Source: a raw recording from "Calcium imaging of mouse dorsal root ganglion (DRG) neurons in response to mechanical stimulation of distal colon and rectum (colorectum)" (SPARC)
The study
The authors record DRG neurons while stimulating the attached distal colon and rectum (colorectum) mechanically, then chemically, to characterise colorectal sensory neurons and locate them in thoracolumbar and lumbosacral ganglia.

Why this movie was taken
It is one of many recordings, each of one ganglion during one stimulus. This is a live ex vivo L2 DRG, still connected to the colorectum, from a female mouse (18.2 weeks, saline group). VGLUT2 sensory neurons express GCaMP6f, which brightens when calcium rises. The stimulus, read from the file name, is probably graded distension (steps from 15 to 60 mmHg); onset times are not recorded. Only a small share of a ganglion's neurons serve the colon. Top: widefield fluorescence, reduced in size. Bottom: the same field, aligned, showing each spot's rise over its baseline relative to its surroundings (black none, white 4%), lightly smoothed. It hides field-wide changes; movement, focus shifts or debris can light it up, and rings or crescents are probably dust. 175 frames, about 35 s (timed from this mouse's other recordings); one frame in 12 was kept, so brief events can be missed. Scale not recorded. Not chosen for its content; it may be uneventful.

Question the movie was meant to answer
Do any neurons in this ganglion change their calcium signal during the recording, and if so, where and when?

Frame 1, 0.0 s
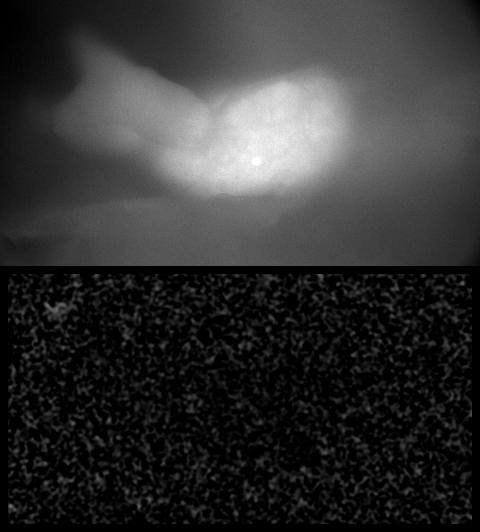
The L2 ganglion holds the cell bodies of sensory neurons whose peripheral axons run to the body, a small share of them to the colorectum, and whose central axons enter the spinal cord. When the gut wall stretches, mechanically gated channels in the colonic endings depolarise them. If spikes follow and invade the soma, voltage-gated calcium channels open and GCaMP6f brightens, usually rising fast and decaying over a second or more. Graded distension should therefore pick out scattered single cells, with low-threshold neurons joining at gentle pressures and others only at pressures nearer the noxious range.

At this moment the ganglion appears quiet. The bright oval is probably the soma-rich body, and the dimmer tissue joined to it is probably nerve or root, where axons contribute less signal. Single somata mostly blur together because light from many depths overlaps. One cell-sized spot near the ganglion's lower margin far outshines the rest, yet it shows no rise over baseline, so it may be a neuron with high resting calcium or strong expression, or a damaged cell, rather than one responding now. The only faint rise lies beside the tip of the dim tissue, outside the soma-rich body, which suggests slight movement rather than firing.

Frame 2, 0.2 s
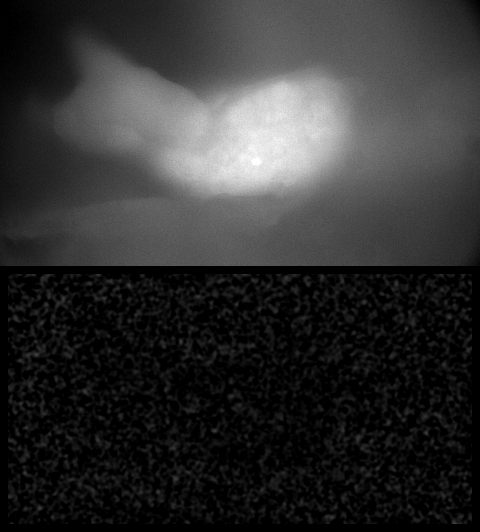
The ganglion's neurons stay quiet over this fifth of a second: no soma, including the outstandingly bright one, rises above its baseline. Either no colonic spikes are reaching these cell bodies yet, or any calcium entering them is too small or too deep to see through the overlapping light.

The faint rise beside the tip of the dim tissue has already gone. A somatic GCaMP6f transient usually takes longer than this to fade, and the patch lay outside the soma-rich body, so its loss supports the earlier reading of slight movement over firing. Cell outlines near the bright neuron look a little crisper, but without a matching rise over baseline this is more likely a small shift in focus than calcium entry. The bright neuron's steadiness still fits high resting calcium, strong expression or damage, and one short interval cannot separate these.

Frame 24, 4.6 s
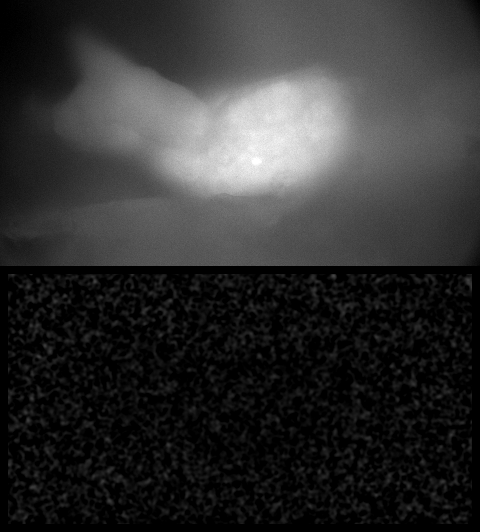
The ganglion's neurons remain quiet for these four seconds or so: no soma rises above baseline and holds it. A burst of spikes reaching a soma would usually lift GCaMP6f for around a second, so a sizeable response in a visible neuron should have shown. Single spikes could be missed: in a similar ganglion preparation, spikes at 4 Hz still gave separate transients, so each fades within a fraction of a second (PMC6513768). Calcium entry in deep cells could also be lost in the overlapping light.

The one repeated change lies off the tip of the dim nerve or root, outside any visible soma. The patch there returns near 0.8, 1.8 and 2.6 s and faintly near 4.0 s, and vanishes in between. A beat of about one second at a free tissue edge suits slight rocking, perhaps from bath flow, better than firing.

The outstandingly bright neuron's dimmer rim holds within about 1%, though its centre sits at the display's ceiling and could hide a modest change. Had it been caught just after firing, the rim should have dimmed, so a sustained cause (high resting calcium, strong expression or damage) becomes more likely.

Since onset times are unknown, the colon may not yet be distended, or the pressure may be below threshold for the few colonic neurons here.

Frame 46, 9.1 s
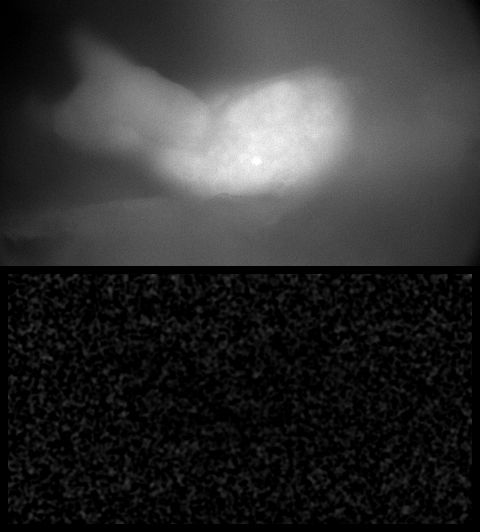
The ganglion's neurons still show no calcium response: over these four and a half seconds no soma in the cell-rich body rises above baseline and stays up. The outstandingly bright neuron's rim also holds its level, which again favours a lasting cause over recent firing.

The one clear local change is again the patch beside the tip of the dim nerve or root, which pulses near 5.0, 6.0, 7.0 and 8.2 s, strongest at 8.2 s, each time lasting a few tenths of a second and vanishing between. A fixed fibre firing bursts once a second could do this, but axonal activity should probably extend along the bundle, and this stays off the tissue's free edge. The edge more likely rocks slightly, and against its dark surroundings even a tiny shift gives a measurable percentage change. A driver with a steady beat, such as bath flow, is my guess.

The whole preparation also shifts at about 6 s by only 1–2% of the bright neuron's width, too little to interpret alone. Either colonic input has not begun, or it is not reaching these somata at a detectable level.

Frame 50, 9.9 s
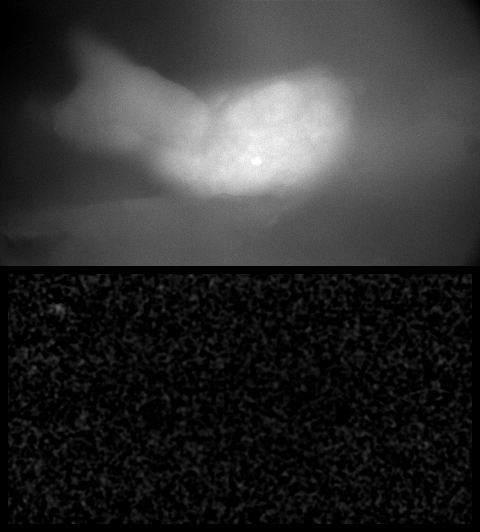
The ganglion's neurons stay silent: no soma in the cell-rich body gains calcium over these 0.8 s, and the outstandingly bright neuron holds its level. Any colonic input is still too weak, too sparse or too deep to detect.

The only tissue change is again at the tip of the dim nerve or root. A weak patch is barely hinted at by 9.5 s, is clearer at 9.7 s and is a little stronger at 9.9 s. This gradual build-up weakens my earlier argument that the signal is too brief for calcium, because a rise over a few tenths of a second could fit a burst of spikes. Its place still argues against firing: it lies just off the tissue's free edge, where no cell body is visible, and the signal does not extend along the bundle. Slow drift or flexing of that edge, repeating over the recording, remains the likelier cause. A faint out-of-focus fibre there cannot be excluded.

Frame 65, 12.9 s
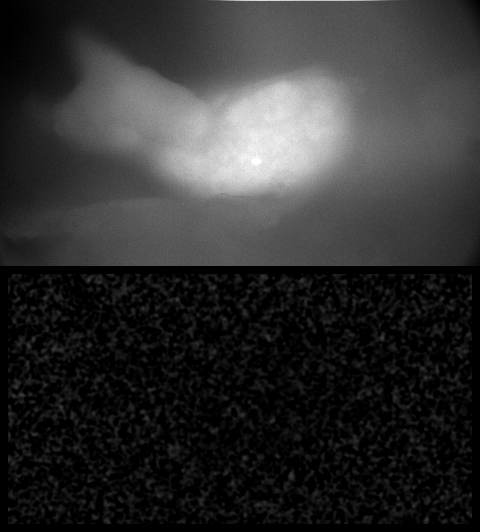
The ganglion's neurons remain silent through these three seconds: no soma in the cell-rich body rises above baseline and stays up, and the outstandingly bright neuron holds its level. If distension has begun, it has not recruited any colonic neuron visible here.

The weak patch beside the tip of the dim nerve or root keeps returning. It fades by 10.9 s, is back at 11.3 s, gone at 11.9 s, back at 12.5 s and gone again at 12.9 s, in the same place and at similar strength. The slow build-up at 9.9 s was therefore one phase of a repeating beat of roughly one second. Colonic contractions usually cycle more slowly, so pulsing bath flow nudging the free edge is my guess, though sparse sampling could disguise the true rhythm. The ganglion and the sheet below stay in place and equally sharp, so any movement is local to the tip or very small. Rhythmic firing in an unseen fibre is possible but less likely, with no somatic partner visible.

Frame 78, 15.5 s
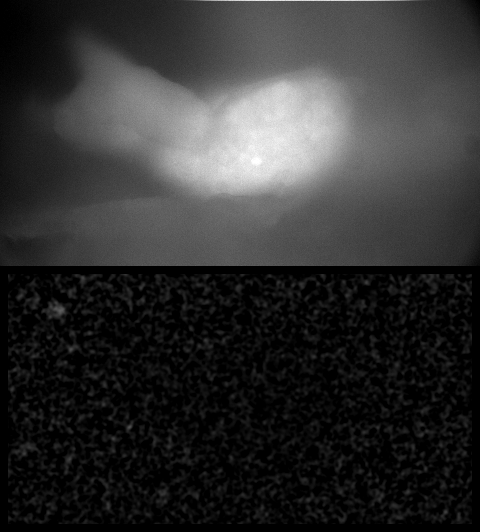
The ganglion's neurons are still silent nearly halfway through the recording: over these 2.6 s no soma in the cell-rich body rises above baseline and stays up, and the outstandingly bright neuron holds its level. If the colon is already distended, its stretch-sensitive afferents are not driving a detectable response in the somata visible here.

The weak patch beside the tip of the dim nerve or root keeps its beat of about one second: it is clear at 13.3 and 13.5 s, gone at 13.9 s, fainter and broader from 14.3 to 14.7 s, nearly gone at 15.1 s and strong again at 15.5 s. Its strength varies from beat to beat but its timing stays close to regular, which suits a steady mechanical driver such as pulsing bath flow better than spontaneous firing. The patch lies where fluorescence is very low, so even a tiny change in stray light counts as a percentage rise, and no signal spreads along the axons.

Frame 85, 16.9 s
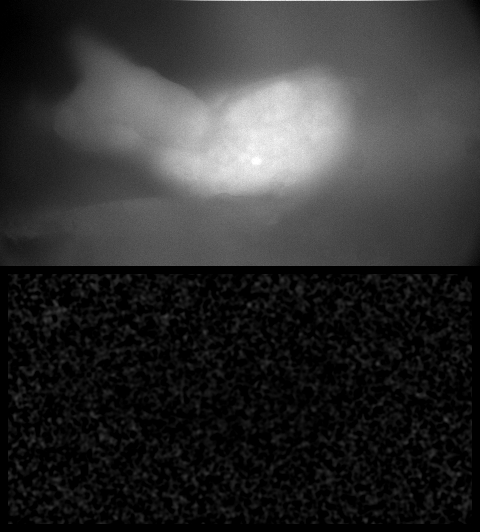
The ganglion's neurons remain silent: over these 1.4 s no soma in the cell-rich body gains calcium, and the outstandingly bright neuron holds its level. If the colon is being stretched, its afferents are still not driving a detectable response in the somata visible here.

The weak patch beside the tip of the dim nerve or root completes another cycle. It fades at 15.7 s, is gone at 15.9 and 16.1 s, is back at 16.5 s, clearer at 16.7 s and fading again at 16.9 s. The roughly 1.2 s between peaks keeps to the earlier beat, so a pulsing source such as bath flow remains the best guess. Between pulses the site falls below its own average, which a resting fibre that only gains calcium would not be expected to do. A rise and fall at one spot, with no spread along the axons, suits slight rocking of tissue or stray light better than firing, but an out-of-focus fibre cannot be excluded.

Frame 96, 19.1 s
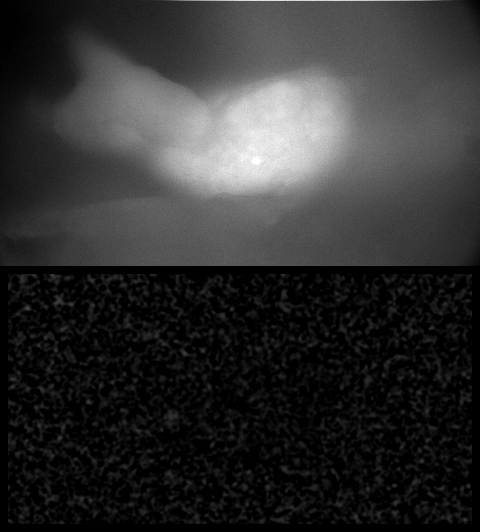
The whole preparation lurches at the end of this interval, and one possible responding neuron appears with it. Between 18.7 and 19.1 s the ganglion, nerve and adjoining sheet move together, by about 4% of the bright neuron's width, toward the ganglion margin opposite that neuron. A tug through the attached nerves, perhaps from the colon being distended, could do this, but it is a guess.

A soft, roughly cell-sized rise is hinted at from about 18.3 s in the ganglion's lower flank, where the soma-rich body meets the dim nerve or root, and is clearest at 19.1 s. A colonic neuron beginning to fire could look like this, with light from a deep soma blurred by overlying tissue. But it reaches only about 1% and peaks in a single kept frame just as the tissue moves, so noise or movement could explain it; a real burst should grow or persist over the next second. The outstandingly bright neuron holds its level, and no other soma rises.

The patch beside the nerve or root tip keeps pulsing, near 17.9 and 18.7 s, and appears alternately in two places more than a cell's width apart, which favours moving tissue, stray light or debris over a fixed fibre firing.

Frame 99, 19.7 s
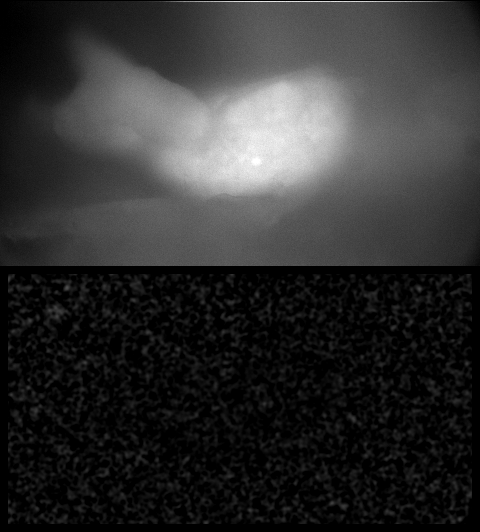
The preparation stays displaced while the candidate responder in the ganglion's lower flank fails to sustain its signal. The whole field, moved since 18.7 s, holds its new position, about 6% of the bright neuron's width away, through 19.7 s. The soft rise of 19.1 s is only hinted at by 19.3 s and lost in the noise at 19.5 and 19.7 s. A burst large enough to fill a soma with calcium should usually have kept GCaMP6f bright through this 0.6 s, so noise or the lurch itself explains it better than sustained colonic firing. A single spike or a very small transient in a deep neuron cannot be excluded, because isolated spikes fade faster. No other soma rises, and the outstandingly bright neuron holds its level.

A faint rise sits on the sharp upper edge of the dim nerve or root at 19.3 and 19.5 s and is gone by 19.7 s, while the patch off its tip weakens at 19.5 s and returns at 19.7 s. Signals confined to edges, without spread along the axons, suit movement better than spikes.

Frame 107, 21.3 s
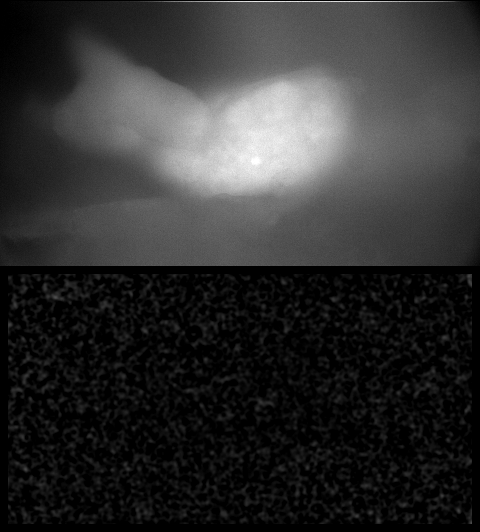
The ganglion's neurons still give no convincing calcium response over these 1.6 s, and the outstandingly bright neuron holds its level. The candidate in the lower flank has not returned, so its brief rise at 19.1 s is best treated as noise or movement.

A weak rise just above the bright neuron is up by 19.9 s, clearest at 20.9 and 21.1 s. It began only after the preparation lurched, and it stays while the tissue creeps further from its starting place, reaching about a tenth of the bright neuron's width by 21.3 s. A neuron stimulated by the same tug could share this timing. But a faint ring sits here, and its far side darkens as the near side brightens, which suits tissue sliding past dust on the optics better than a soma filling with calcium.

The patch beside the nerve or root tip is compact at 19.9 s, shifted by 20.3 s, diffuse by 20.7 s, nearly lost at 21.1 s and faintly back, smeared, at 21.3 s. A fixed fibre filling with calcium should keep its shape and place, so moving tissue, stray light or drifting material remains the better explanation.

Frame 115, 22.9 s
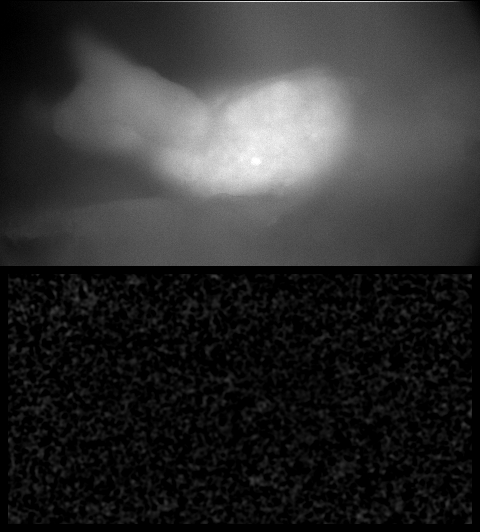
The ganglion's neurons still show no clear calcium response over these 1.6 s. The weak rise just above the outstandingly bright neuron persists through the interval, strongest near 22.1 s, but it neither builds like a burst nor decays like one. It stays up while the whole preparation remains displaced and creeps slightly further, to just over a tenth of the bright neuron's width. With a brightened near rim and a darkened far rim, it fits a fixed ring of dust over shifted tissue. A deep neuron firing steadily during the same tug would brighten as a filled spot. The tissue keeps its sharpness to within 1–2%, so refocusing has little part in it. The bright neuron itself holds its level.

The patch off the nerve or root tip is smeared at 21.5 s, absent at 21.9 s, compact at 22.3 s and weak and diffuse by 22.9 s, again unlike a fixed fibre filling with calcium.

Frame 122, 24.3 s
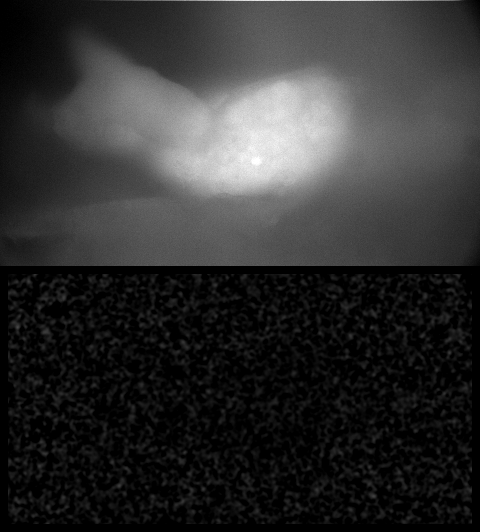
The whole preparation springs most of the way back toward its starting place, with no neuron showing a convincing response. It stays displaced by about a tenth of the bright neuron's width until 23.7 s, and by 24.1 s nearly two-thirds of that shift is gone. The displacement thus lasted about 5 s. Graded distension in a similar preparation used 5 s pressure steps (PMC6513768), so a distension step pulling on the nerves is a likely cause, though no pressure trace confirms it.

The weak rise just above the outstandingly bright neuron holds through 23.7 s and fades from 23.9 s to near the noise by 24.3 s, as the tissue returns. A soma whose firing stopped with the pressure might also fade then. But the spot is one rim of a ring whose opposite rim darkened during the shift, so dust over moving tissue is much the better reading.

No other soma rises, and the bright neuron holds its level. The patch off the nerve or root tip keeps changing shape and place, nearly absent at 24.1 s, still unlike a fixed fibre firing.

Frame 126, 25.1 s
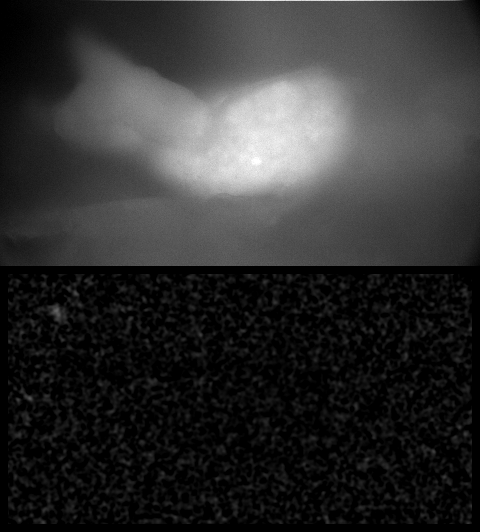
The ganglion's neurons stay silent over these 0.8 s: no soma rises above baseline and holds it, and the outstandingly bright neuron keeps its level. The preparation rests near its starting place, and the weak rise just above the bright neuron stays near the noise, as expected if that rise depends on displacement and not on firing.

The patch off the nerve or root tip gives useful evidence. At 24.3 and 24.5 s its site is unusually dark, below its own baseline; by 24.9 s it is weakly raised, and by 25.1 s compact and brighter. A firing fibre should rise from a resting level, whereas a signal swinging both ways suits something moving in and out, although a baseline that includes earlier flicker could exaggerate the dip. A fainter streak beside the blunt end of the same tissue also appears by 25.1 s, again off the axons, which hints at shared movement or stray light.

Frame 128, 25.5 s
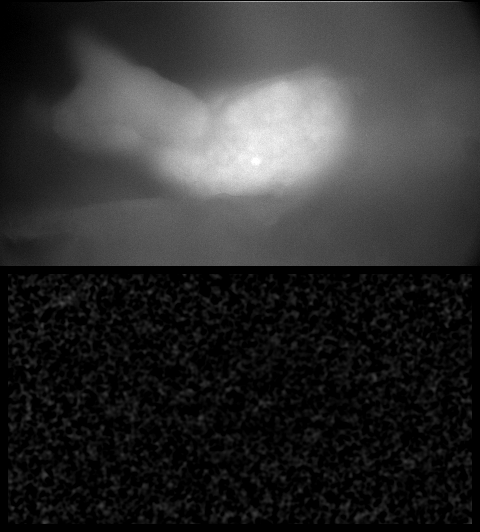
The preparation begins a second lurch, in the same direction as the first, while its neurons stay silent. Ganglion, nerve and sheet move together from 25.3 s, by several per cent of the bright neuron's width by 25.5 s, only about 1.5 s after the first displacement ended. A new tug on the attached nerves, perhaps the next distension step, would explain it, though pressure was not recorded. The outstandingly bright neuron holds its level. The faint rise just above it starts to return as the tissue moves, as a displacement effect should. No soma in the cell-rich body shows a rise of its own.

The patch off the nerve or root tip fades by 25.3 s. By 25.5 s only a faint, drawn-out smear remains, lying closer to the tip itself. Calcium clearing from a fixed fibre should dim in place, so a signal that shifts and spreads as it weakens again suits movement of the tissue edge or stray light. The fainter streak beside the blunt end has largely gone by 25.5 s.

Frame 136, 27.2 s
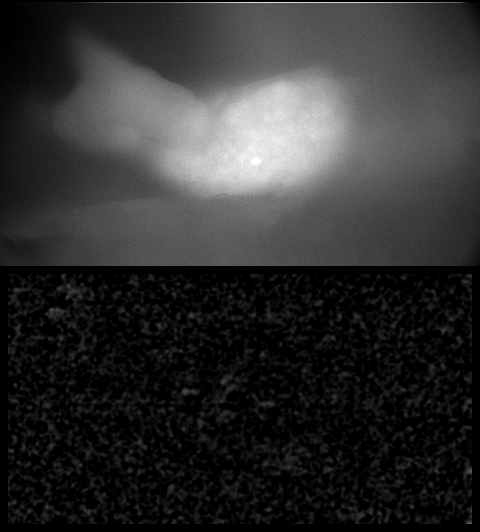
The second displacement grows here, and no neuron responds convincingly with it. Ganglion, nerve and sheet move together, by about 15% of the bright neuron's width by 26.1 s and slightly more by 27.2 s, well beyond the first displacement. If a distension step is pulling on the nerves, a stronger pull would fit a higher pressure, but that is a guess.

With the movement, from about 25.7 s, a faint oblique streak appears along the cleft where the soma-rich body meets the dim nerve or root, a small flattened spot just inside the nerve, and again the rise just above the bright neuron. A group of neurons recruited by the same stretch could switch on together. But these marks lie at a tissue boundary, in the axon-rich nerve and on faint rings, and a diffuse rise also appears below the ganglion's lower margin by 27.0 s. Tissue sliding past fixed dust and uneven light explains them all better. The bright neuron holds its size and level.

The signal off the nerve or root tip is nearly lost at 26.1 s, then returns as two separate patches by 27.0 s, again unlike one fixed fibre.

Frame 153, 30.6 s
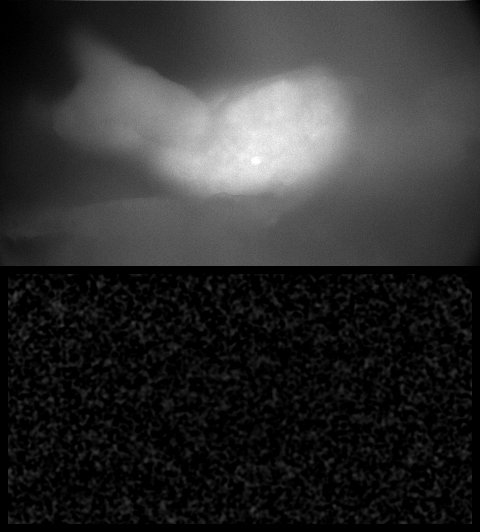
The whole preparation reaches its largest displacement and then drops back, with no neuron showing a calcium response. It moves slowly on, mainly toward the ganglion margin opposite the bright neuron, to about a fifth of that neuron's width at 30.0 s, and more than half of this is gone by 30.6 s. Like the first, this displacement lasted about 5 s. In another ganglion, recorded during distension named in the file, the tissue also jumps in 5 s steps about 1.5 s apart. Distension steps pulling on the nerves are therefore the likeliest cause, and the larger second shift would fit a higher pressure.

The spot just inside the nerve sharpens into a crescent, clearest at 30.0 s, with similar arcs at the cleft and within the soma-rich body; all are gone by 30.6 s. Each is bright on one side and dark on the other, and in other recordings of this ganglion the sides swap when the tissue moves the opposite way. A soma filling with calcium would brighten as a filled spot whichever way it moved, so these are dust rings exposed by sliding tissue. A thin straight line crossing tissue and background at 29.0 and 29.4 s is probably a camera feature exposed the same way.

The patch off the nerve or root tip persists, changing shape, and has almost faded by 30.6 s. The outstandingly bright neuron holds its level.

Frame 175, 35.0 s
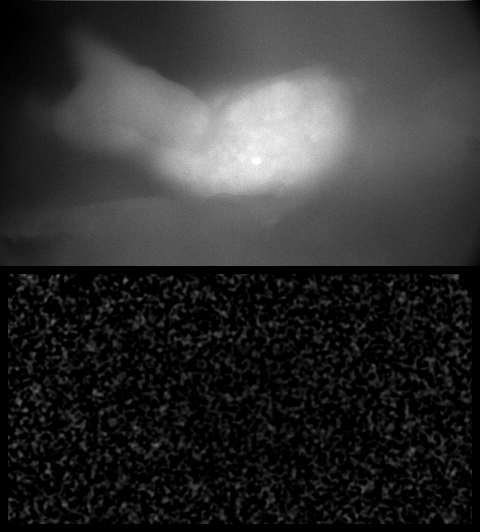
The ganglion's neurons end the recording as quiet as they began. Over these 4.4 s no soma in the cell-rich body rises above baseline and stays up, and the outstandingly bright neuron holds its level. At 35.0 s the speckle strengthens across tissue and background alike, so it is image noise and not many cells firing together.

The preparation keeps relaxing but ends about 5% of the bright neuron's width from where it began, and the arcs do not return. The patch off the nerve or root tip still pulses, near 31.4, 32.2, 33.4 and, most clearly, 34.4 s, and again looks like movement or stray light.

Over the whole 35 s, then, no neuron shows a convincing calcium response. The soma-rich body as a whole only dims, by about 1.4%, as bleaching would do, so no ganglion-wide rise was hidden. The two 5 s displacements suggest that distension was applied, which makes the silence more telling. A local rise of about 3% lasting most of a second should have stood out; smaller, briefer or deeper responses would not. Anatomy also predicts few responders: tracing from the mouse distal colon found neurons mainly in L6, with fewer in S1 and T13–L1, and reported none in L2 (PMC11263295). The silence does not show that L2 lacks stretch-sensitive colonic afferents.

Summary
The L2 ganglion houses sensory cell bodies, a few of which may send axons to the colorectum. Stretch of the gut wall should depolarise their endings; if spikes invade the soma, calcium enters and GCaMP6f brightens, for a fraction of a second after one spike and longer after a burst. No soma convincingly did so in 35 s, and the soma-rich body as a whole only dimmed, by about 1.4%, probably from bleaching. One outstandingly bright neuron near the lower margin held its level. What did change was position. The whole preparation was displaced twice, from about 18.9 to 23.9 s and, about twice as far, from 25.3 to 30.4 s, reaching a fifth of the bright neuron's width. Arcs in several places, and a faint rise just above the bright neuron, came and went with these shifts and mark tissue sliding beneath fixed dust. A patch off the tip of the dim nerve or root pulsed about once a second throughout. It pulses at the same rate in this ganglion's other recordings, whichever stimulus was used, so it does not report colonic input.

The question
I saw no neuron convincingly change its calcium signal. A local rise of about 3% lasting most of a second should have stood out, so the movie argues against large or sustained responses in visible somata, but not against weak, brief or deep ones. The only candidate left is a soft 1% rise in the lower flank at 19.1 s, lost by 19.5 s; it peaked just as the tissue lurched and did not recur with the larger shift, so noise or movement is likelier. Pressure was not recorded, but the two 5 s displacements match the 5 s pressure steps published for this kind of preparation (PMC6513768), and a ganglion recorded during named distension jumps in the same rhythm. Distension was therefore probably applied, at least in the last half, and these neurons did not visibly answer. Tracing from the mouse distal colon reported no labelled neurons in L2 (PMC11263295), so few responders were expected.

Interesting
1. One neuron stays far brighter than its neighbours without fluctuating. It may have high resting calcium, strong expression or damage. I am confident that its rim is steady within about 1%, but its centre sits at the display's ceiling, and the cause is unknown. Depolarising it with high potassium under dimmer exposure, adding a dead-cell dye and measuring GCaMP6f by antibody staining would help separate these.

2. The preparation moved in two 5 s displacements about 1.5 s apart, the second larger. I am confident of the movement and fairly confident that distension pulling on the nerves caused it. Recording gut pressure with the imaging, then repeating with the nerve trunk clamped to the dish between colon and ganglion, would test this. Colonic contraction is less likely if nifedipine was in the bath, as in the published preparation (PMC6513768).

3. The spot just above the bright neuron looked at first like a deep cell firing. It rose during both displacements and fell between them, is one rim of a ring, and brightens on the other side when the tissue moves the opposite way in other recordings. I am confident that it is dust. Rotating the camera or imaging a blank field would confirm it, and tracking each ganglion's displacement could reveal stimulus timing where none was logged.

